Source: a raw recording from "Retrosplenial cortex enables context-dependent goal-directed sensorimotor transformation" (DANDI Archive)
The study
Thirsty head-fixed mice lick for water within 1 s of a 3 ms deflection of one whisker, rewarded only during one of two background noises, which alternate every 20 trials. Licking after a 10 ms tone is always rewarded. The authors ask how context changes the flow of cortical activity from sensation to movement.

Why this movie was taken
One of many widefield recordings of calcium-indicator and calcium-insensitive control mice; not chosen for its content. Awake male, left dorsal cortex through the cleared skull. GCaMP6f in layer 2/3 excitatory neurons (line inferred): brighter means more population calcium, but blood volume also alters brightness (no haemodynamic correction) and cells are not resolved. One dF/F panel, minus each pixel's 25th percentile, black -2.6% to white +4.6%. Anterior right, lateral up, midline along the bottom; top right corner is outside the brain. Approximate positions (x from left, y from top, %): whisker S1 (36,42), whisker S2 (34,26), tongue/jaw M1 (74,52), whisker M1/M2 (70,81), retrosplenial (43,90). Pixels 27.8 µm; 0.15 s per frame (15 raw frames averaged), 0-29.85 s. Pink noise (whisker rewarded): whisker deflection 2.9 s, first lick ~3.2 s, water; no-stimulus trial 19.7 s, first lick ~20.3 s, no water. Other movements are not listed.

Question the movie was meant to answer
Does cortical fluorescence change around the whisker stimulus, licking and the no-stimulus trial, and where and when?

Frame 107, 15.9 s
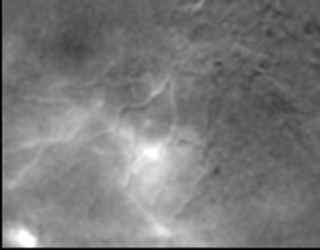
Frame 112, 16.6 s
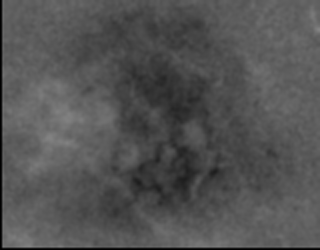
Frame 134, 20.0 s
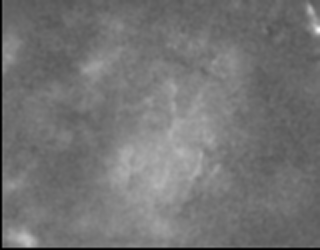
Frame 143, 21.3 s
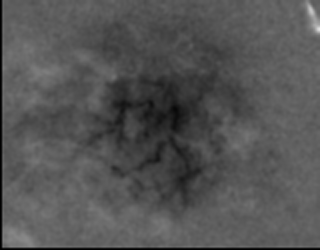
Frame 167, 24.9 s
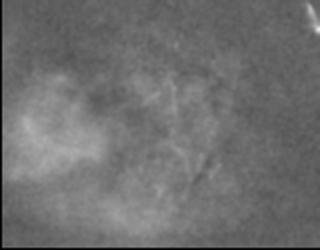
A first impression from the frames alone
A small whisker-S2-like focus is present about 1.5 s before an unrewarded lick, with no touch. Seen: a short bright streak near the listed whisker S2 position is present at 18.8, 19.5 and 20.0 s and becomes a clear focus at 20.4 s, while whisker S1 is not comparably bright at 18.8-19.5 s. A compact streak beside tongue/jaw S1 accompanies it at 18.8-19.5 s. The notes recorded the S2 focus only from 20.0 s. The no-stimulus trial starts at 19.7 s and the first lick is at about 20.3 s, so this activity precedes both. Inference: higher-order somatosensory neurons may carry touch expectation, self-generated whisking or a touch-like state that biases the animal to lick. One trial, an approximate area position close to auditory cortex, and unmeasured face movement keep this tentative.

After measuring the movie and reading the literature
Brief cortical streak before a lick isn't touch-S2
A small bright streak does appear about two seconds before this mouse's one unrewarded lick in this clip, but it lies about 0.6 mm from where touch activates its second whisker area, stands out mainly because neighbouring auditory-region cortex goes dark after a burst, and preceded only 1 of 11 movements examined in this mouse.

The first reader proposed that whisker S2 lights up about 1.5 s before an unrewarded lick, with no touch, perhaps as touch expectation. The test this needs, no-stimulus trials with and without licks plus face video, cannot be run here. What can be run speaks against it.

A short oblique streak is really there, at (93-95, 65-66) px at 18.6-18.9 s and again close by at 19.8-20.1 s, well above pixel noise, with the same shape (r=0.88). Whisker S1 is weaker then. A patch beside tongue/jaw S1 peaks at 18.45 s. Image movement cues are flat from 17.5 to 19.65 s, and GFP controls show no match. Changing the pixel baseline does not remove it.

Three measurements change its meaning. First, order: it emerges from a larger event at the listed auditory position, 2.5% at 18.0 s. The streak's own brightness peaks at 18.3 s and is at the clip's 16th percentile by 19.2 s, when the auditory locus is at -1%. Its contrast follows its difference from the auditory locus (r=0.88 and 0.87 in two RD039 clips), not its own brightness. The shape followed 4 of 4 auditory peaks with a deep after-dip and 0 of 10 others, by a cut-off chosen afterwards. The second rise merges into the movement-related activation leading to the lick.

Second, place: touch S2 in this mouse is at (115,65), stable when any one trial is left out, and touch contrast is higher there than at the streak in 4 of 4 trials. The streak is 0.6 mm posterior. A non-C2 part of S2 or an auditory belt field remains possible.

Third, repetition: raised contrast preceded 1 of 11 RD039 movements.

Against this reading: a local excess (z 2.4) survives removal of the neighbouring signals, the early and late shapes match, and such high contrast is rare in this clip. A weak local source is not excluded.

The best account, inferred, is the rim of an auditory-region event followed by ordinary lick-onset activation; cause and any vascular share are untested. The nearest paper opened shows widefield activity predicting self-initiated actions seconds ahead; S1 neurons projecting to S2 depolarise about 260 ms before spontaneous licks; spontaneous sensory-like motifs are known. Text searches of the source paper found no account of wS2 activity before catch-trial licks. What is left as new is the place and shape of one episode.

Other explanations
(a) Self-generated whisking or jaw movement, about 15%. For: orofacial patch at the same time; whisking bouts modulate auditory neurons. Against: no image-based cue at 17.5-19.65 s, though small whisking would be missed. Needs face video.
(b) Touch expectation in whisker S2 biasing the lick (first reader), about 3%. Against: off touch-S2 in 4 of 4 trials, near-baseline brightness at 19.2 s, 1 of 11 movements. For: precedes this lick, with a local excess beyond its neighbours (z 2.4); n=1.
(c) Blood volume or vessel as the main cause, about 5%. For: no haemodynamic correction; a dark trough with vessel shapes at 17 s; the auditory dip that exposes the streak could be partly vascular. Against: fast rise, no vessel through it, absent in GFP.
(d) Motion, baseline choice or averaging, about 2%. Flat motion proxies. Re-zeroing each pixel to its median instead of its 25th percentile leaves the streak (amplitude 1.06 becomes 1.22 at 18.6 s). Averaging 15 raw frames (0.15 s) cannot make a streak lasting several frames, but hides order within 0.15 s.

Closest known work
Nearest: PMC9671502 (Mitelut 2022; opened by keyword): widefield activity predicts self-initiated lever pulls, and licks, seconds ahead; most information in limb somatosensory cortex. Same: pre-movement widefield activity in mice. Differs: many trials, decoding, no S2 focus. Left as new here: only the place and shape of one episode.
PMC4915810 (opened): S1 neurons projecting to S2 depolarise about 260 ms before contact in spontaneous unrewarded licks of trained mice. Resembles the late rise, not the 18.6 s streak; single cells in S1.
PMC7026117 (opened): spontaneous motifs resembling sensory responses, including quiet wakefulness; not linked to licking.
PMC13326863 (opened): spontaneous whisking modulates about 6% of auditory cortical neurons. Supports the movement rival.
PMC8285666 (opened): touch evokes focal wS1 and wS2, then orofacial suppression; stimulus-aligned.
PMC4770424 (opened): auditory fields including AAF and DA; the passages read do not place the streak.
PMC13346651, PMC6972923, PMC7758730: abstracts only, not opened.

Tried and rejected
Touch-S2 identity: rejected in 4 of 4 touch trials. Vessel and frame-motion artefact: not supported. 25th-percentile baseline as the cause: rejected. General pre-movement marker: 1 of 11. My first count (1 of 9) used stray-light jumps only and missed the recorded 23.3 s lick and a bout near 8.4 s in rec_16214546; a check adds them. These eleven mix touch-triggered licks with unlisted movements, so few are self-initiated licks like the one here. Maximum-in-window contrast: non-specific, above 0.5% in dozens of unrelated frames. Template and cut-offs were chosen after seeing the movie. Raw frames, face video and figures were not available.

